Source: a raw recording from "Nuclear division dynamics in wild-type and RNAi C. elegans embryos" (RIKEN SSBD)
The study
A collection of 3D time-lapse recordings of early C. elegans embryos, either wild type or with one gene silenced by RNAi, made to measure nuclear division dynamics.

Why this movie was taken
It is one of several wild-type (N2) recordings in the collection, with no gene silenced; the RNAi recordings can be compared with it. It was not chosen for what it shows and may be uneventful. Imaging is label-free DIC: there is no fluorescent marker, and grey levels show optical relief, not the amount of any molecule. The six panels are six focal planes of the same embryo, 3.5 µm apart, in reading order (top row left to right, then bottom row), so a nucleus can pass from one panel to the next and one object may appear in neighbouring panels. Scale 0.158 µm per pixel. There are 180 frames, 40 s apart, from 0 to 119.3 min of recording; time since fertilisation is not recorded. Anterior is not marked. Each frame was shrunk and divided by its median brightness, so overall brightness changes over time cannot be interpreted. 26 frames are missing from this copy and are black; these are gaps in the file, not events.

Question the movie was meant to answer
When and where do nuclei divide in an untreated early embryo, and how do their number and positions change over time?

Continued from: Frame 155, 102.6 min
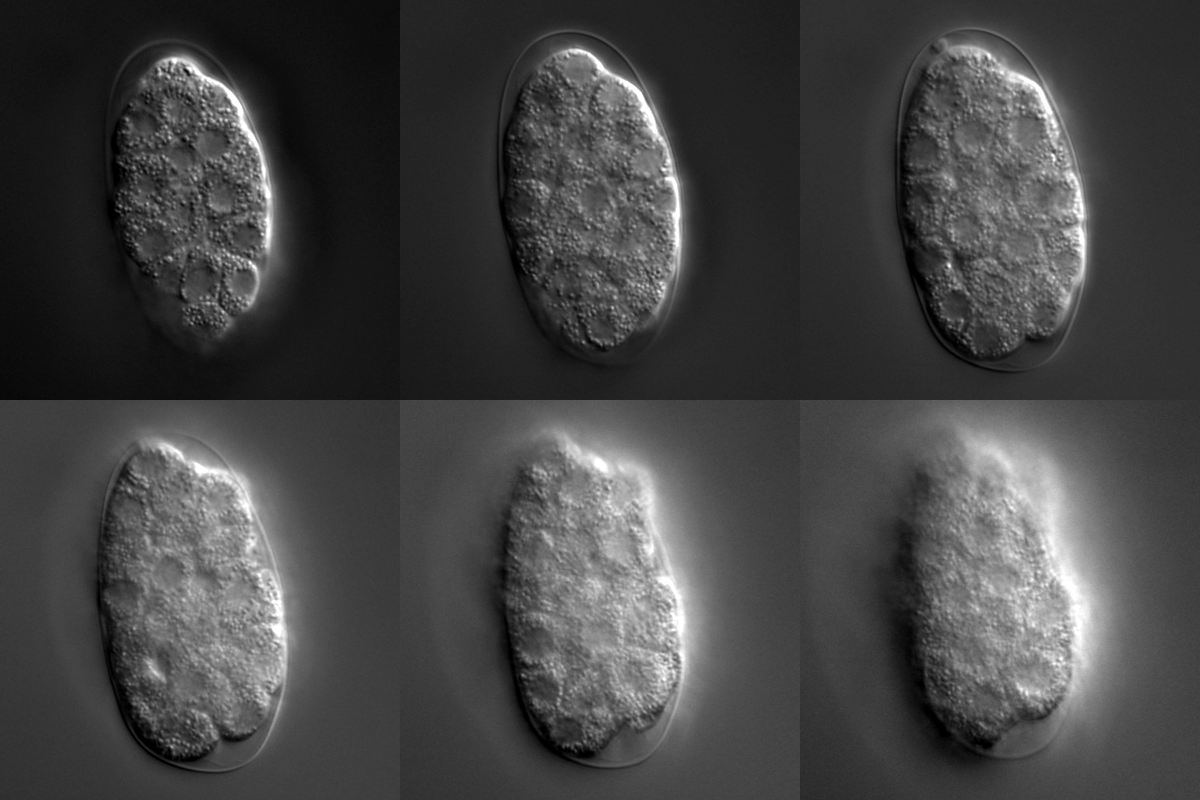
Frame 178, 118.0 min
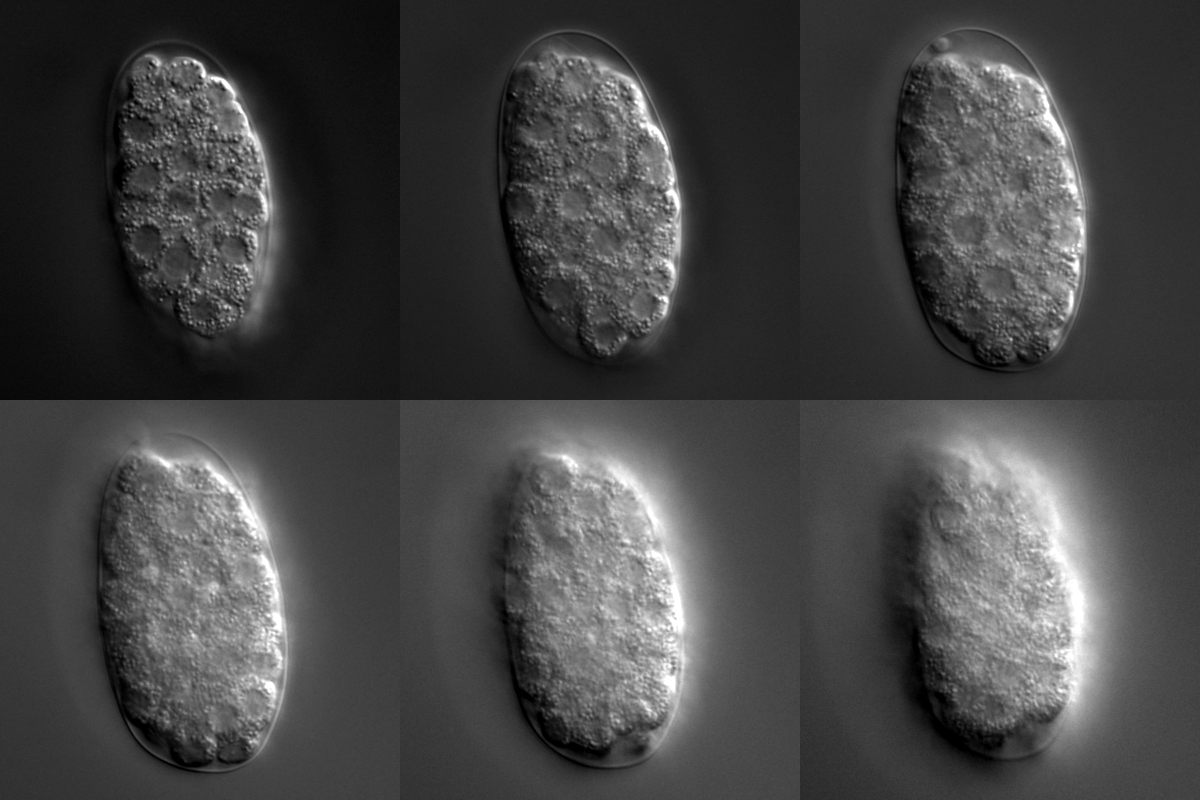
The embryo is probably passing through the next AB round, which would take AB descendants from about 32 toward 64. Shallow and deep nuclei were mostly clear until 108.0 min, but many faded over the next few minutes, and by 115.3–118.0 min the anterior surface had become a row of small knobs, as expected of mitotic rounding and cleavage without growth. Round nuclei fill the shallow side at 118.0, so cells there have probably finished dividing or have not yet started; synchrony seems looser than in earlier rounds. The gap since the last AB nuclear loss, near 86 min, is about 25–30 min, continuing the slowing.

Other cells also changed. One deep posterior cell swelled outward into a ball by 108.0 min and lost that outline by 112.6, probably through mitosis. In the middle planes, the nucleus of a cell at the posterior pole broadened, then vanished by 112.6. Two lobes now sit there, but the older notch separates them, so a neighbour spreading into the gap remains possible. The pole cell above it, a D daughter, still has its nucleus.

Two interior nuclei in the posterior half have kept sharp outlines at mid-depth since about 105 min, through this whole round. They could be two of the four gut precursors, whose cycle is long, but they were not traced from Ea and Ep.

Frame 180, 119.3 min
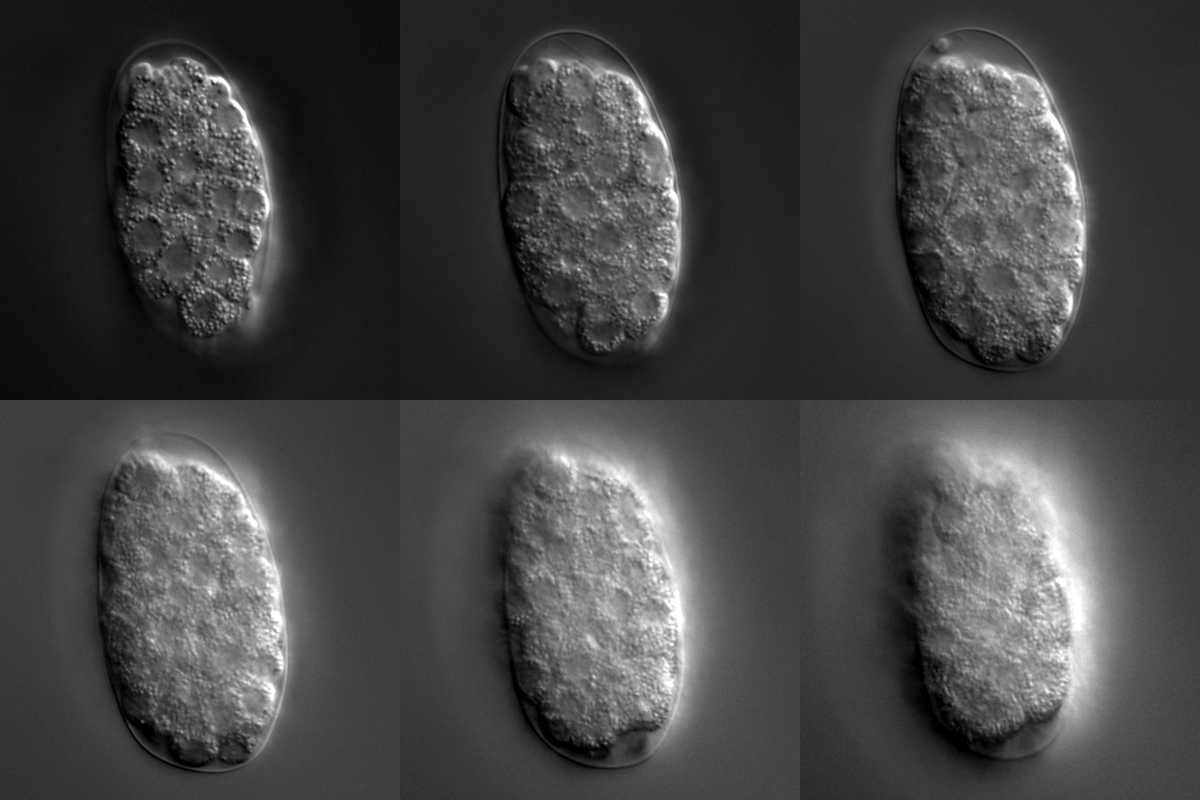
The embryo is finishing the latest AB round, with daughter cells rebuilding their nuclei. Anterior cells are still small knobs, so cortical tension has probably not yet fallen, but clear discs now stand out among them in the second-shallowest plane, where they were fainter at 118.0 min. Round nuclei persist along the shallow side with no new furrows, which fits early interphase there. A slight focal shift could account for some of the added sharpness.

One deep anterior cell kept a round nucleus through 118.6 min, but by 119.3 its outline is weaker and less even. It may be a late cell reaching envelope breakdown, though the same depth shift could explain this.

At the posterior pole, the shallow cell with a nucleus ringed by granules is unchanged; it has held that nucleus for many minutes, so it says nothing about the deeper pole cell. The two lobes and notch there remain, and whether that cell divided or a neighbour spread in stays open. The recording ends before the whole embryo settles, so a final count cannot be read.

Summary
The embryo divides a fixed cytoplasmic volume through cycles set by lineage. Cortical polarity and spindle placement make the divisions unequal, while the shell and cell contacts help arrange the daughters. The pronuclei had met at 0 min, and between 4.7 and 6 min a posteriorly displaced furrow made AB and P1. AB divided near 18 min and P1 by 20 min, giving the four-cell diamond that was in interphase at 26.0. The AB daughters divided around 31 min, EMS by 35.3, and P2 by 38.0, completing eight cells. AB rounds then began near 44, 61 and 86 min, with a looser one around 110–118. The other lineages divided out of step: MS near 51 min, E near 53, C probably near 56, P3 near 63, the MS daughters near 72, the C daughters probably near 80, Ea and Ep probably near 92, and D near 97. Nuclei vanished at mitosis, re-formed, enlarged and moved within their cells. By 119.3 min many smaller nuclei filled the embryo, as expected of cleavage without growth. Mitotic cells rounded, then probably relaxed and adhered, repacking their neighbours.

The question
The movie answers this partly: clearly to eight cells, then lineage by lineage for the larger non-AB cells, and less surely for AB descendants. Nuclear discs rose from two joined pronuclei (0.0 min) to four in separate cells (26.0), then eight cells formed (38.7), with P2's daughter nuclei still re-forming. AB cells led; P1-derived cells followed minutes later, with small P3 forming posteriorly. AB nuclear losses were separated by about 14, 14, 16–17, 24–25 and finally 25–30 min, so cycles lengthened. Between 61 and 86 min the AB and MS-derived cells each divided while Ea and Ep did not. Nuclei spread from mid-zygote through the embryo's length and depth (72.6, 119.3). Crowding, deep blur, coarse focal spacing and missing frames prevent exact late counts; about 26 cells at 72.6 min, and 32 and 64 AB descendants later, are expectations, not counts.

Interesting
1. The anterior shell space is wide at 0.0 min, almost filled at 26.0 and partly open again at 119.3. Cortical tension may repeatedly draw cells inward. The change is clear, its cause uncertain, since the embryo could also shift inside the shell. Membrane-labelled volumes plus acute myosin inhibition would test this.

2. Around 31 min the shallow ABa–ABp boundary moved anteriorly and the deep one posteriorly, and the daughters stayed offset. Chiral cortical flow drives such a skew in other embryos (PMC4269833) and contributes to the earlier AB tilt (PMC7394549); I am fairly confident of the skew here, not the mechanism. Labelled spindles and cortical myosin, with flow perturbed, would test it.

3. Ea and Ep, followed from E's cleavage, lay about one focal plane deeper by 86.6 min, with cells above and P4 shifted about 4 µm toward them. They kept their nuclei until about 91 min, some 20 min after the MS daughters divided, close to the 19 min lag reported elsewhere (PMC4152275). This is probably the start of gastrulation, at moderate to good confidence; neighbour repacking could contribute. Lineage tracing with an *end-1* or *end-3* reporter and apical myosin imaging would test identity and constriction. In other work, losing *wee-1.1* shortens the Ea and Ep cycle without visibly harming gastrulation (PMC4152275), so the delay may not be essential; imaging ingression directly in that mutant would test whether it helps.

